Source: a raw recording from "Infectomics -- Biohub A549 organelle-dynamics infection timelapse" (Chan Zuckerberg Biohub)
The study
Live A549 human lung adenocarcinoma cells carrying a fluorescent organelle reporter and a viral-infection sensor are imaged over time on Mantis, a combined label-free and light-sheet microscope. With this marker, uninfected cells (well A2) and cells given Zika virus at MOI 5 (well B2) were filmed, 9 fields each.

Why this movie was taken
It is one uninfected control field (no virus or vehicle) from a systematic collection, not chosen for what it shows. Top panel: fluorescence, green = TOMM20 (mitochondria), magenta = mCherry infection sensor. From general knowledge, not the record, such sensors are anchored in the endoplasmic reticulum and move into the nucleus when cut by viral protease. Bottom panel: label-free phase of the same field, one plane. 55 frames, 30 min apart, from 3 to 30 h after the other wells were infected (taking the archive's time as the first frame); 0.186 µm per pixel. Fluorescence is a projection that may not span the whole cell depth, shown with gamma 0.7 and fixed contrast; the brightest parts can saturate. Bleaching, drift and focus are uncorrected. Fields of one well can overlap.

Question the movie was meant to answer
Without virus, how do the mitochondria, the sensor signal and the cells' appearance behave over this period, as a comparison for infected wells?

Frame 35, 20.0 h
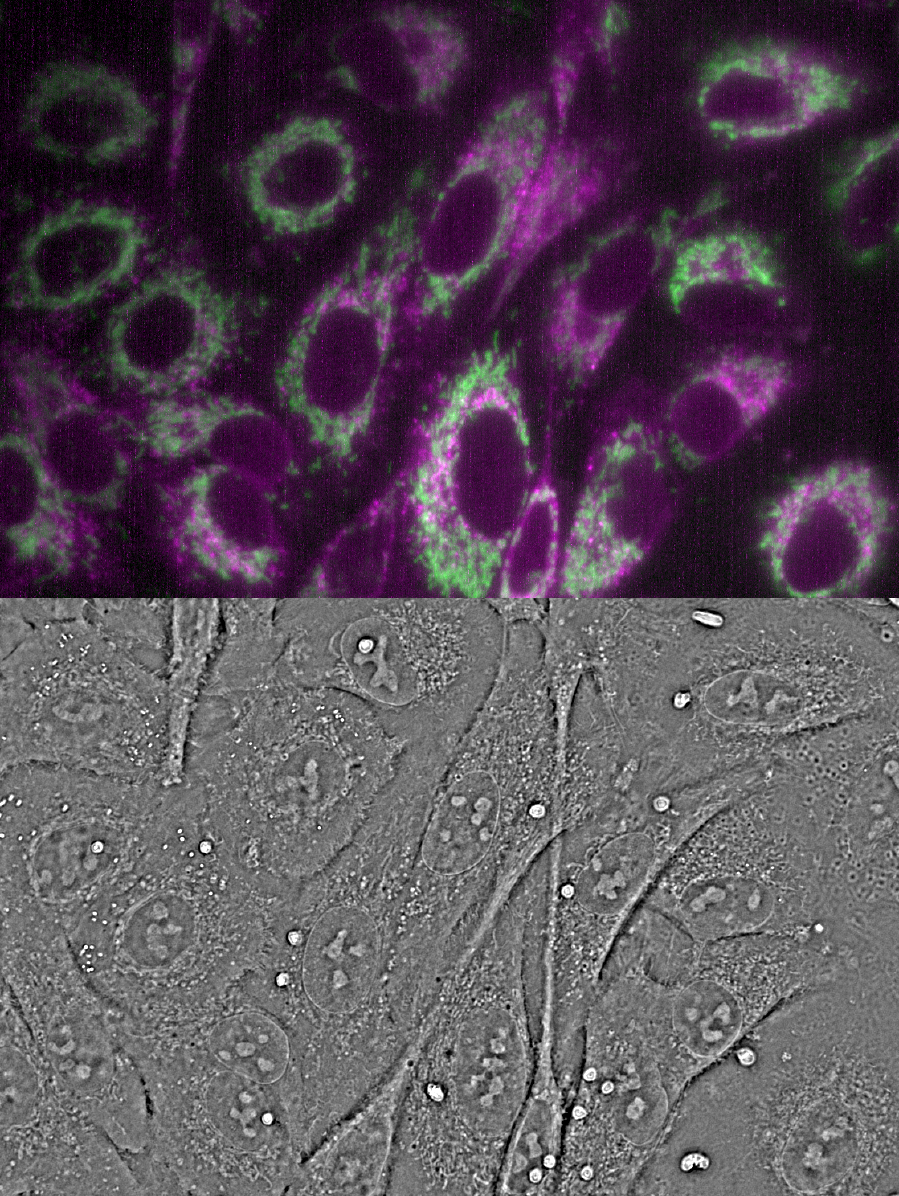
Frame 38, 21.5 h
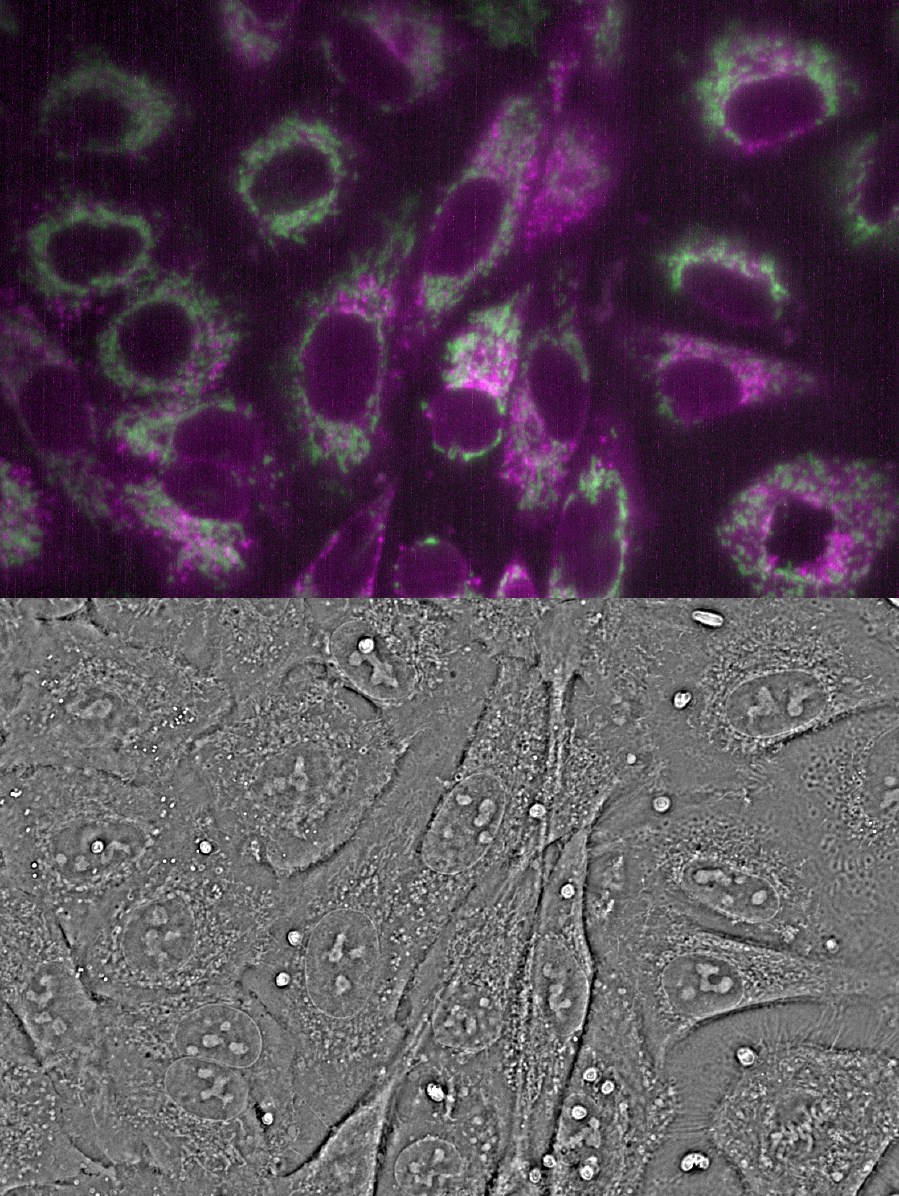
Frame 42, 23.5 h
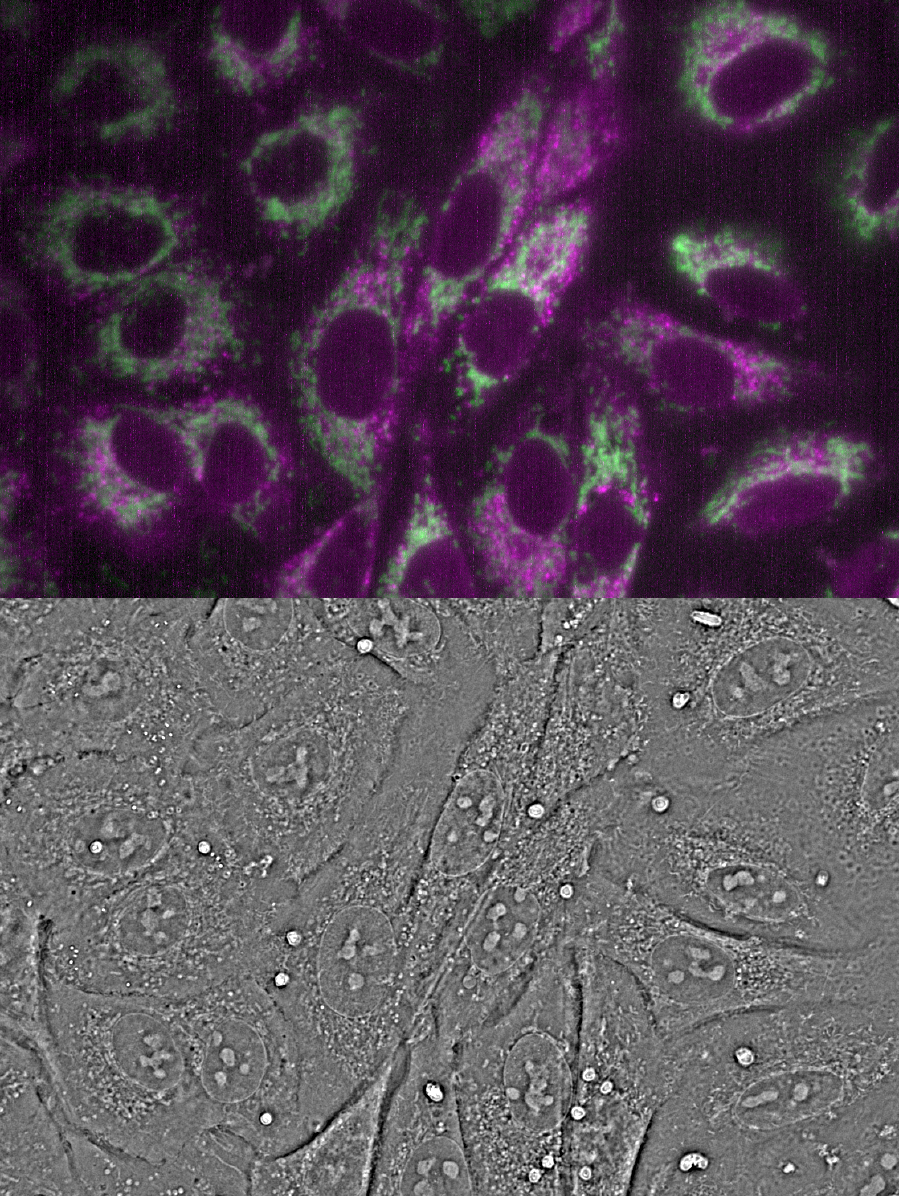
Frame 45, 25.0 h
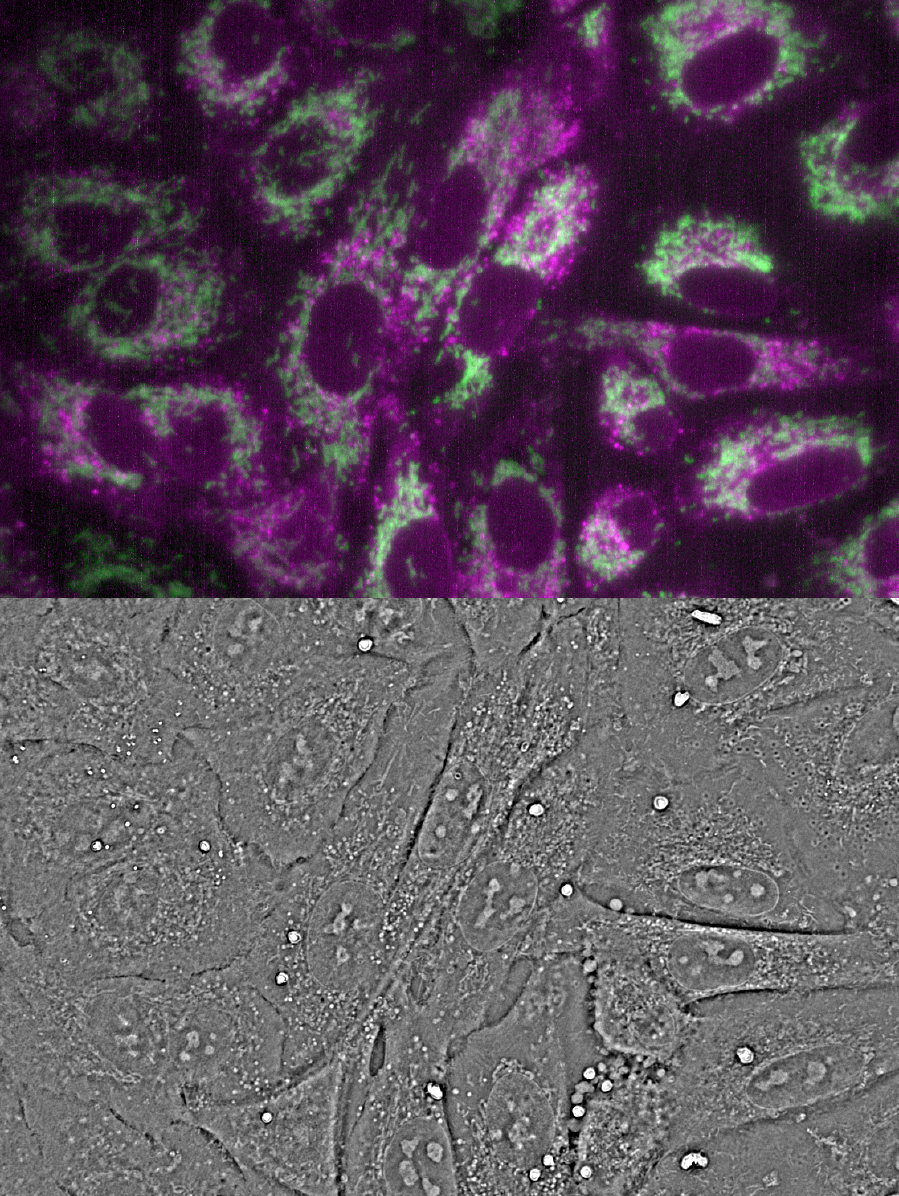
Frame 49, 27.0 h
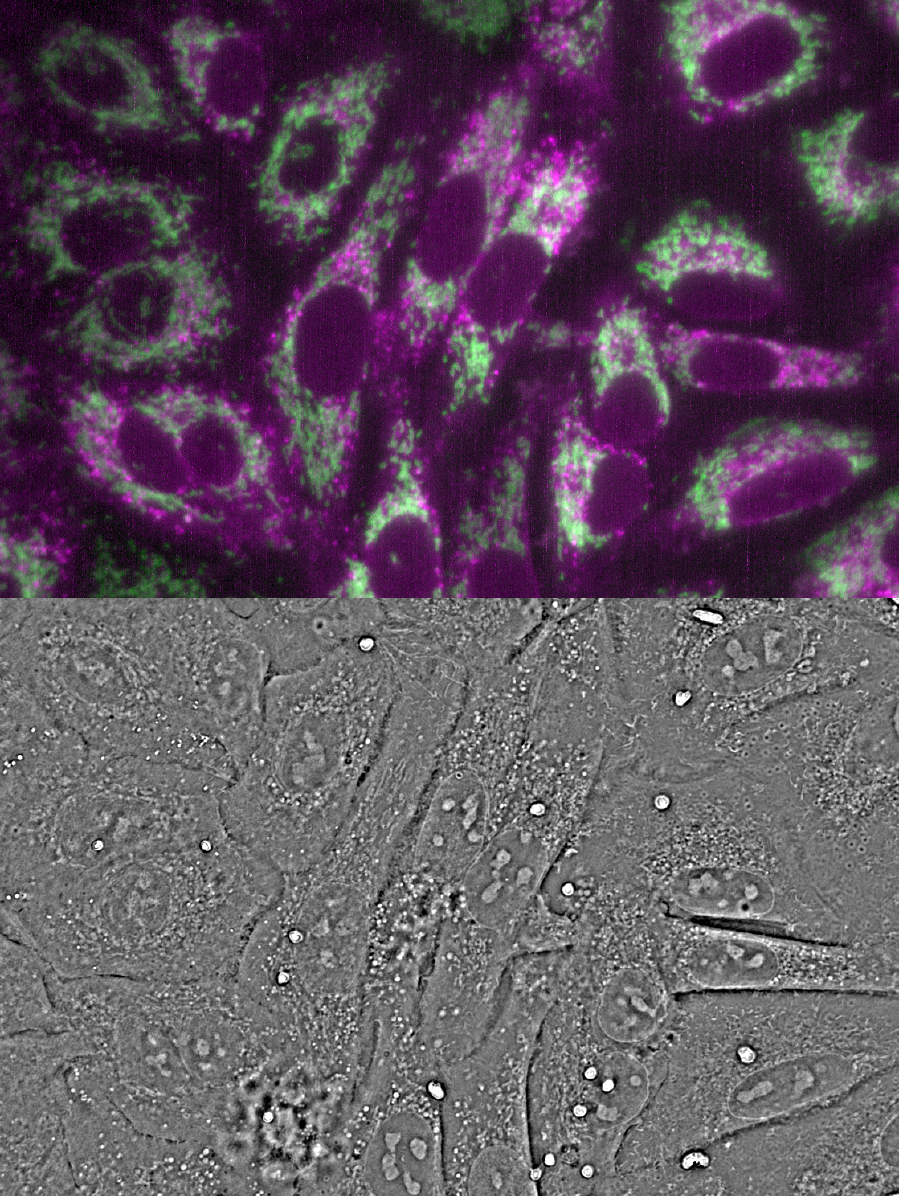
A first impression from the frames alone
An organelle-filled fan without a visible nucleus of its own seems to persist after its parent cell body collapses. Seen: from about 19 h the elongated cell splits its cytoplasm into a nucleus-bearing body moving down and a broad fan of sensor and mitochondria moving up, with only a narrow phase strand between them. The body becomes a triangular remnant with few mitochondria and its outline vanishes at 26-26.5 h, yet sensor-rich cytoplasm with threads still sits at the fan's place at 26-28 h. Inference: the fan may have been cut off as an enucleated cytoplast carrying most mitochondria, which could also have compromised the mitochondria-poor body. The alternatives are that the fan was always a second, overlapping cell or merged visually with the neighbour beside it. The notes never explain what happened to the fan.

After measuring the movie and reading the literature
Fan without a nucleus vanishes with its cell
In one uninfected lung cancer cell, a patch holding roughly a third to a half of its visible mitochondria sat far from the nucleus for about six hours, then was lost from view in the same half hour in which the nucleus-bearing part collapsed; whether the two parts were still joined at that moment could not be settled.

Two limits come first. This is one cell and one event, and the deciding test, whether the strand between fan and body stayed continuous to the end, could not be run on a projection and a single phase plane at 30 min steps. The substitute, a ridge trace in phase, did not beat shifted controls: the strand was strictly lowest in 4 of 15 frames before the collapse, tied in 6, beaten in 5, and also lowest in one frame after it.

What is seen. In this uninfected A549 field one elongated cell lengthens from about 16 to 19 h. Its organelle-rich front becomes a compact fan at upper centre while its nucleus lies in a triangular body at lower left, about 88 um away. The fan shows no nucleus in phase or as a sensor shadow. Its mitochondria-to-sensor ratio, 0.29-0.40, matches the parent's 0.30-0.39; the neighbour's range, 0.40-0.75, touches it. By eye the strand is clear to about 25 h and ambiguous afterwards. The first half of the observation is therefore right.

The reported persistence is not. The body is outlined at 26.0 h and a rough mass at 26.5 h. In the same step a disc on the fan loses 64% of sensor and 87% of TOMM20. A larger box that also takes in the neighbours loses 45% and 18%. The neighbours themselves hold their signal, so whole-field focus or bleaching does not explain this. Sensor-rich cytoplasm seen there later belongs to them; one is a daughter of the division at 20.5-21.5 h.

Could the excerpting of the data have produced it? The fan's lack of a nucleus could in principle be a depth effect of the projection, and its loss could be movement out of the projection; phase, in one plane, agrees with neither but cannot exclude them. Hand-placed regions and a cropped body limit the shares: about half of the TOMM20 in view lay in the fan at 19.5 h and about 30% at 25 h, and body TOMM20 rose before the collapse, which goes against a body starved of mitochondria.

The likeliest account is one over-stretched cell that collapsed as a whole (about 70%). That is inferred from joint timing; cause and mechanism are untested. No comparable fan was found in 0 of 5 other movies by eye. The record is silent. Nearest known work is the rupture of perturbed dendritic cells into motile pieces (PMC7265309); what is left as new is a single unperturbed A549 cell with organelles and nucleus far apart for about six hours.

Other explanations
1. Enucleated fragment cut off before 26 h, lost at about the same time as the body (about 15%): not excluded, since strand continuity in frames 46-47 is undecided; needs a coincidence or a shared trigger.
2. Fan survives after 26.5 h, moved out of the projection or plane (about 5%): no object with its ratio is seen beside its site, but depth is not covered.
3. Fan always a second overlapping cell, with nucleus out of view (about 7%): against, continuous from the parent's front, same ratio, no nucleus in phase; the ratio ranges of fan and N1 touch.
4. Remaining probability: other, such as a mixed event with neighbours' cytoplasm.
Separate point: the signal at frames 48-51 is the neighbours', which accounts for the reported persistence. Whole-field focus loss or bleaching does not explain the loss, as N1 and N2 hold their signal. That loss of mitochondria harmed the body is untested; body TOMM20 was rising beforehand.

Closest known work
PMC7265309 (opened, passages), the nearest: dendritic cells without microtubules or Lfc advance competing protrusions and rupture into motile pieces; in Lfc-null cells more than 25% auto-fragment into migratory cytoplasts. Same: two ends pulling apart in one cell. Differs: perturbed immune cells in channels or gel, rupture demonstrated. Left as new here: only one unperturbed A549 cell with organelles and nucleus far apart for hours, rupture not shown.
PMC10723291 (opened, passages): Rac-pathway mutant C. elegans distal tip cell splits off a persisting enucleate patch. Same: nucleus-free piece beside nucleated one. Differs: mutant worm, patch persists.
PMC2645504 (not opened, abstract): model of cytofission and fragmentation. PMC12341899 (not opened, abstract): artificially enucleated cells migrate. PMC13419584 (not opened, abstract): neutrophil cytoplasts in lung capillaries.

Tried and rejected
Automatic ratio segmentation of the fan locked onto another cell; replaced with hand-placed discs, not blinded. Fixed-axis strand averaging inconclusive. Minimum-path strand test not discriminating against shifted controls. Granular cluster on the strand at frame 48 as the relocated fan: sensor there does not rise (0.327 to 0.325), so not supported. Second spindle cell's top-edge 'island' as another example: at the field edge, undecided.

